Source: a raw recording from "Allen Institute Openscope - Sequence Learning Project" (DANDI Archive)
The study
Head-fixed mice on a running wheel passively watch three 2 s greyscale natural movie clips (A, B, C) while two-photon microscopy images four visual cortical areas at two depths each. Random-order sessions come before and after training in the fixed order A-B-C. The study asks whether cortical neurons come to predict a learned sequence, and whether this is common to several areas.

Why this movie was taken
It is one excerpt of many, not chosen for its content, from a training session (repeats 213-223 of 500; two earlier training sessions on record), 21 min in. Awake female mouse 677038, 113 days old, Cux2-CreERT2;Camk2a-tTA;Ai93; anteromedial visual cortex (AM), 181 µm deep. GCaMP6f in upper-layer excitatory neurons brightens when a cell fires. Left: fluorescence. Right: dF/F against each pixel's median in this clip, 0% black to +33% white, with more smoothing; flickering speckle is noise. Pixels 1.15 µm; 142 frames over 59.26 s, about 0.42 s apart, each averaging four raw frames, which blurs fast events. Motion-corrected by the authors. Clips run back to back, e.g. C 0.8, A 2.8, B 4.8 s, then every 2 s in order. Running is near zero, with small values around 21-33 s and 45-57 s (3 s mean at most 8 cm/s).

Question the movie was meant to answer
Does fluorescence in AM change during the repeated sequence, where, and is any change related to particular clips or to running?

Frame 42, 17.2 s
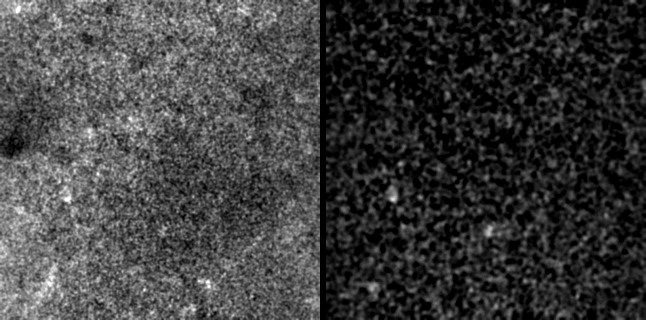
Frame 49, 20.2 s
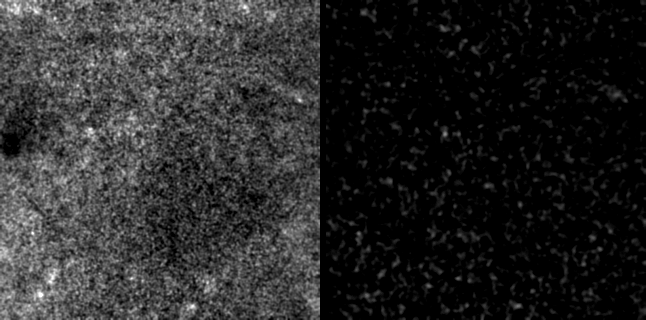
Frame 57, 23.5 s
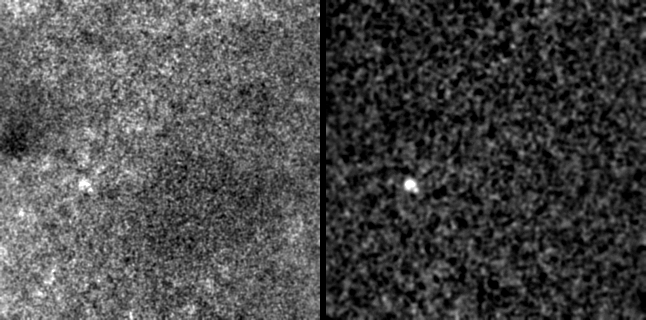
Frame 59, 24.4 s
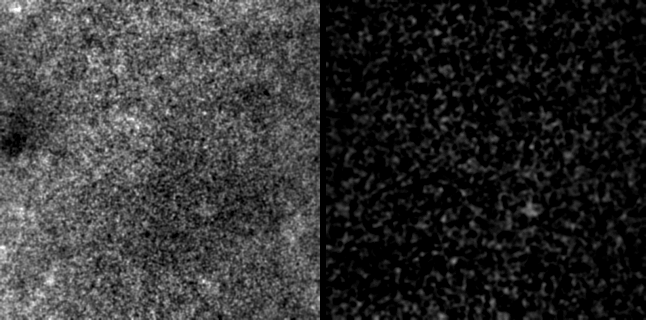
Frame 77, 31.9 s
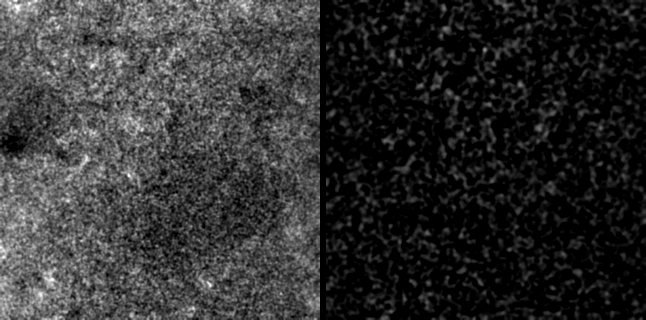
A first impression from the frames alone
The same two distant cells appear to light up together twice, 21 s apart, in different clips. Frames: at 17.2 s (0.4 s into B) two soma-sized signals appear together. At 38.7 s (1.9 s into C) two signals reappear at matching positions in the close-up, and the second still seems faintly present at 39.5 s. Neither is evident in the other close-ups shown. The notes treated the 17.2 s pair as a one-off and did not report its return. Inference: joint firing at two different clip phases fits shared input or a small co-active ensemble better than a common visual feature. Established: spontaneous and evoked ensembles are known in layer 2/3, so the novelty would be a pair that is tied to neither clip. The signals are weak, so chance coincidence is possible.

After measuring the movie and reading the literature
Two distant brain cells flash together twice
In one minute of recording from a mouse watching repeated film clips, two spots the size of nerve cells, about 120 micrometres apart, each lit up clearly only twice, both times together and at different points in the films, but two coincidences are too few to show that the cells are linked.

Two spots the size of cell bodies, about 120 µm apart in AM layer 2/3, brighten together at 17.2 s and again at 38.7 s, at the same places within about 2 px. Each rises about 12 % against noise of 1.8 %. In the second event one fades while the other grows to 18 % at 39.1 s, so their time courses are not copies.

Each site has two clear events (z>4), and 2 of 2 coincide. Without those frames their correlation is about zero, and no third site is active in both. Cell 2 also has a weaker unshared rise at frame 46 (z 3.6), and cell 1's second event is near the noise maxima of the smoothed map.

The raw data were averaged four frames at a time, so "together" means within 0.42 s; the order of firing is lost. Averaging cannot place signal at two separate spots, and motion, focus or brightness are unlikely. The 59 s excerpt is the real limit: it yields only two events, and it is why an apparently exclusive pair can arise.

Neither a fixed clip phase nor measured running explains the pair. At each event's phase, 0 of 8 or 0 of 9 other repeats show either cell. Three-second mean speed is 0 in the bins containing both events. Pupil, eye and body movement are not available; fidgets recruit many neurons in such mice. The second event falls in a small burst with at least five other sites, while the first is nearly private.

Chance is not excluded. Allowing for all pairs, an exact-frame match has p 0.005-0.038, but ±1 frame gives 0.035-0.12. Over thresholds 3.5-6 the ranges are 0.002-0.05 and 0.005-0.16, and at threshold 3 the pair does not qualify. The movie has no general excess of repeated pairs, and the pair was chosen after looking.

The same field was aligned in two earlier sessions: 0 of 2 show the pair. Ten days earlier the first site fired strongly while the second was silent. Depth differs by 8-10 µm, so identity is uncertain, but nothing supports a lasting bond.

Seen: two joint events. Untested: cause. Coactive cells and ensembles in spontaneous and evoked activity, including ones found in a single session, are established in layer 2/3. This is an ordinary instance of shared fluctuation, or luck; the full session of 40,019 raw frames would decide.

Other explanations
1. Chance among many sparse cells, about 43 %. For: 14 sites with two or more events, 10 with exactly two; p up to 0.16 at ±1 frame; no general excess; 0 of 2 same-field movies show it; a different pair, (21,62)-(305,202), coincides three times. Against: exact-frame p 0.002-0.05 at thresholds 3.5-6.
2. Motion, focus or brightness artefact, about 3 %. Against: shifts at most 0.3 px; residuals of frames 42 and 93 outside the two sites uncorrelated (r -0.01, 43rd percentile); mean brightness high at 42 (100) and near lowest at 93 (67). Not fully clean: frame 42 has one of the largest estimated shifts (-0.3 px) and a high projection on the vertical gradient (rank 137 of 142), and frame 93 a high one on structure (rank 131). The two frames differ in which is unusual.
3. Response locked to one clip moment, about 2 %. Against: two different phases, 0 of 8-9 other repeats. A response occurring on rare trials at two phases cannot be excluded.
4. Two parts of one neuron or plane cross-talk, about 2 %, untested. Against: soma-sized spots, no process seen joining them, unequal time courses in the second event.
The second event lies in a burst with at least five other sites in frames 92-95; a population burst could explain it, but not frame 42, where only (46,287) and an edge point are comparably bright. This belongs to shared drive.

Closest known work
Nearest: PMC8376248 (opened, passages), Long-term stability of cortical ensembles. Same: two-photon imaging of layer 2/3 in awake mouse visual cortex; pairwise coactivation against circular-shift surrogates; ensembles in spontaneous and evoked activity, some in a single session only. Differs: static screen and gratings, ensembles from whole recordings. Left as new: only that this instance is in AM during a trained film sequence, with two events.
PMC13012721 (opened, passages): noise correlations in V1 and higher areas, with a large positive tail, including naturalistic video. Differs: AM not mentioned in the passages read; many cells and trials.
PMC9512619 (opened, passages): fidgets in passively viewing mice co-activate up to 47 % of excitatory neurons, Cux2/Ai93 mice included. Differs: scored from body video, not available here.
PMC8397750 (abstract only): sparse episodic V1 responses to repeated movie clips. Differs: episodes timed to the stimulus.

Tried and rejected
Brightness, shift, focus and shared residual as causes. A third partner: none above z 2.4 in both frames. A general excess of repeated pairs in this movie: none. Threshold scan: holds at 3.5-6 for exact frames, fails at 3, weaker at ±1 frame. All frame pairs: 5 of 9,591, in three groups, have two sites above z 4.5 in both frames, so this kind of recurrence happens elsewhere in the clip. One coincidence run gave no output and was rerun.

